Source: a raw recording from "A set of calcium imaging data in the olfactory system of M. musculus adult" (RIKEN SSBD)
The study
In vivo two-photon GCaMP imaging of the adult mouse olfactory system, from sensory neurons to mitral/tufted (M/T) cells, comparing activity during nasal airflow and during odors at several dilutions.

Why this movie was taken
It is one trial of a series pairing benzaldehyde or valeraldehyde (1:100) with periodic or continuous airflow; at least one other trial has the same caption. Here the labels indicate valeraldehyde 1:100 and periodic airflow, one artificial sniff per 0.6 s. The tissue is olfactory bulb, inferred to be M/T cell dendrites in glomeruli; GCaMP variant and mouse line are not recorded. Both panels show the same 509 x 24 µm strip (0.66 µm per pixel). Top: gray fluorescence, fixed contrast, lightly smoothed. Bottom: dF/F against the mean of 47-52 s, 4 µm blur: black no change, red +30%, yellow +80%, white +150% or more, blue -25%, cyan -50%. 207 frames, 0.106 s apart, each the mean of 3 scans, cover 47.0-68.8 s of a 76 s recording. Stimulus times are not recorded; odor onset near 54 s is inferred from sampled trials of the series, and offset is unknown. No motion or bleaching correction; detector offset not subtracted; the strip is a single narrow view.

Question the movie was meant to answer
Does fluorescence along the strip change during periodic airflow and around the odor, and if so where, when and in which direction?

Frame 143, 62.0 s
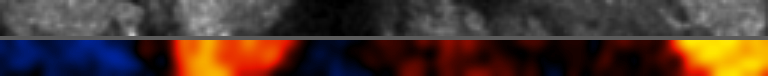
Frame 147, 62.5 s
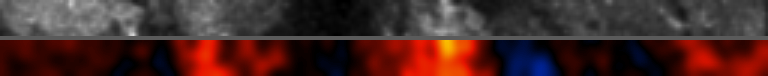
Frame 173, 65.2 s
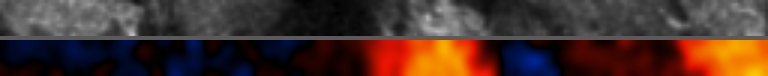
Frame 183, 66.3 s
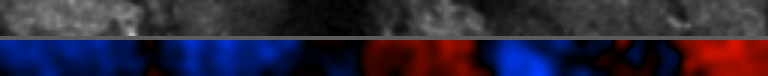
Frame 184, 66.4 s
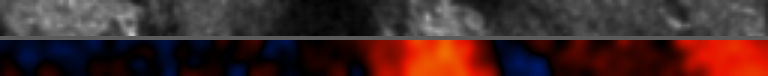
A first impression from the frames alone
The strongest odor responder misses one sniff at odor offset, then builds a large airflow-paced response. Seen: crests exceed 200% during odor. The reload due near 62.3 s is missing and the domain decays to near baseline at 62.7 s. Crests then reach about 65% at 63.0 s and about 120% at 63.5-64.8 s, easing to 78% by 68.4 s. Before odor they were about 10-18%. Other domains still respond to the 62.3 s sniff, so the airflow did not stop. Washout of the original odor should decline steadily. The companion continuous-airflow trial described in the notes stays quiet here. Inference: raised sensory-neuron gain for pulsed air, rebound after transient presynaptic inhibition, odor released again from the mucus or tubing, or a nasal metabolite of the aldehyde (for example its acid) acting on this receptor. The pattern is clear but the cause is open.

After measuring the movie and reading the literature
After odor ends, airflow pulses drive stronger responses
When the odor valeraldehyde stops, the patch of mouse olfactory bulb that answered it most strongly stays silent for one artificial sniff, then responds nearly four times more strongly than before the odor to each following air pulse, in both of two repeat trials but not in the one trial with steady airflow.

The key tests of cause are missing: no vapor trace, valve times, odor-free pulsed trial or sensory-terminal imaging comes with this dataset. What follows is firm on the pattern and open on the mechanism.

Olfactory bulb output cells respond to odor and also, modestly, to pulses of air, here every 0.6 s. Domain F responds most strongly to valeraldehyde. In movie 24 its last odor crest is at 61.7 s. The crest due near 62.3 s is missing; F simply decays, with a fitted airflow term of 6 points against 23 before odor, while A and C still peak. F then rebuilds to crests of 67, 126 and 129%, easing to 82% by 68.3 s, against about 12% before odor. Pacing amplitude is 3.6-3.8 times baseline while A and D fall. The only other valeraldehyde periodic trial, 23, does the same after an earlier offset: ratio 3.8-3.9, so 2 of 2. F shows no boost in the one valeraldehyde continuous trial or in three benzaldehyde trials. C is boosted less, 1.8-2.5 times, in 4 of 4 periodic trials.

Two results narrow the story. First, the skipped sniff is not unique to F: B skips in 4 of 4 periodic trials without an early boost, and C skips after benzaldehyde but not after valeraldehyde. The skip therefore looks like general depression after strong drive, separate from the boost. Second, my first reading that F returns exactly to its airflow timing does not survive a better clock. With a 0.5985 s period, F crests about 55 ms early during odor and 40 ms late afterwards, relative to before odor, in both trials. It has left the odor phase, but has not clearly resumed the old airflow phase.

I still favour a temporary gain increase for air pulses, at about 42%. The close rival, about 37%, is leftover odor whose first sniff is masked by adaptation. Growth over 2-3 sniffs and silence in continuous air argue against it. Late crests, which dilute odor might give, and C's steady +33% plateau in continuous air argue for it. Circuit rebound and a metabolite are less likely and untested.

Motion, brightness, 3-scan averaging and display scaling do not explain a change confined to certain domains and to pulsed air, although sampling is coarse for timing.

The probable source, Iwata et al. 2017, could not be opened, and its Figure 8 or S8 may show these traces. The nearest paper opened, PMC8059884, describes glutamate signals returning slowly after odor. Left as possibly new is a strong, domain-specific boost of air-pulse responses after odor. All trials appear to come from one field, so the claim reaches no further.

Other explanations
1. Residual or re-released odor (tubing, mucus) with the first sniff masked by adaptation, about 37%. For: the skip is general among strongly driven domains; slow decline over about 5 s; F crests late, as dilute odor might; C plateau in continuous air. Against: steady washout should fall from the first sniff, whereas crests grow over 2-3 sniffs; F is silent in continuous trial 21 (n = 1), although steady dilute odor may adapt; the phase is not that of the odor response.

2. Circuit rebound or persistent M/T activity, about 10%, possibly a mechanism for the preferred view. For: D falls to 0.6-0.7 while C and F rise. Against a purely tonic form: no F signal in continuous air.

3. Odorant metabolite such as the acid, about 6%. The delay fits; continuous air should also show it; no direct test.

4. Second odor pulse by design, about 3%. Against: B and D, strong odor responders, do not re-respond then.

5. Motion, brightness, averaging or display, about 2%. Against: opposite changes in neighbouring domains, pacing ratio is insensitive to offset, repetition.

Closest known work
Nearest opened: PMC8059884 (passages read): glutamate input to M/T cells can be inhalation-linked and can return slowly to baseline after odor offset. Same: slow, response-specific after-effects. Differs: in the passages read, no skipped sniff followed by boosted air-pulse responses, and no pulsed against continuous comparison. That combination is what is left as new.

- PMC3578271 (passages read): OFF responses (2% of responding glomerular regions) and rebound firing of some odor-inhibited neurons; F is strongly excited by odor.
- PMC6397952 (passages read): M/T sensitivity to concentration decrements from sniff to sniff; not a multi-second boosted rhythm.
- PMC4585128 (passages read): prolonged odor reduces later odor responses; opposite direction.
- PMC7378796 (passages read): sniff-locking of sensory neurons and M/T cells.
- PMC3761593, Patterson et al. 2013 (tried, not open): title reports an odor afterimage.
- PMC4299258, Connelly et al. 2015 (tried, not open): odorant receptors underlie mechanosensitivity.
- Matsumoto et al. 2009 (reference in a check, not opened): odor-induced persistent mitral discharge.
- Iwata et al. 2017 (not opened; from memory): airflow oscillations and odor phase shifts in M/T cells.

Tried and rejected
Withdrawn from my first version: that F returns to within about 10 ms of its pre-odor phase. This depended on a 0.5998 s clock; with about 0.5985 s it is 40 ms later. Also withdrawn: that the skip is tied to the boost; B skips without one. Rejected: global brightness or motion; skip hidden on the decay (5-6 points against 23); airflow stopped for one cycle (A and C peak at 62.3 s). A is not a valid clock during odor, because it shifts 52-56 ms in valeraldehyde and 137-142 ms in benzaldehyde. Whether air pulses after odor are clean, 68.8-76 s, and odor-free trials could not be tested. Projection and averaging: each frame is a mean of 3 scans, giving about 5.7 frames per sniff, enough for amplitude but coarse for timing; the single thin plane cannot exclude out-of-focus light, and the excerpt hides the full recovery. Neither would create a change confined to pulsed air and one odor. Ten searches found no report of this combined pattern.

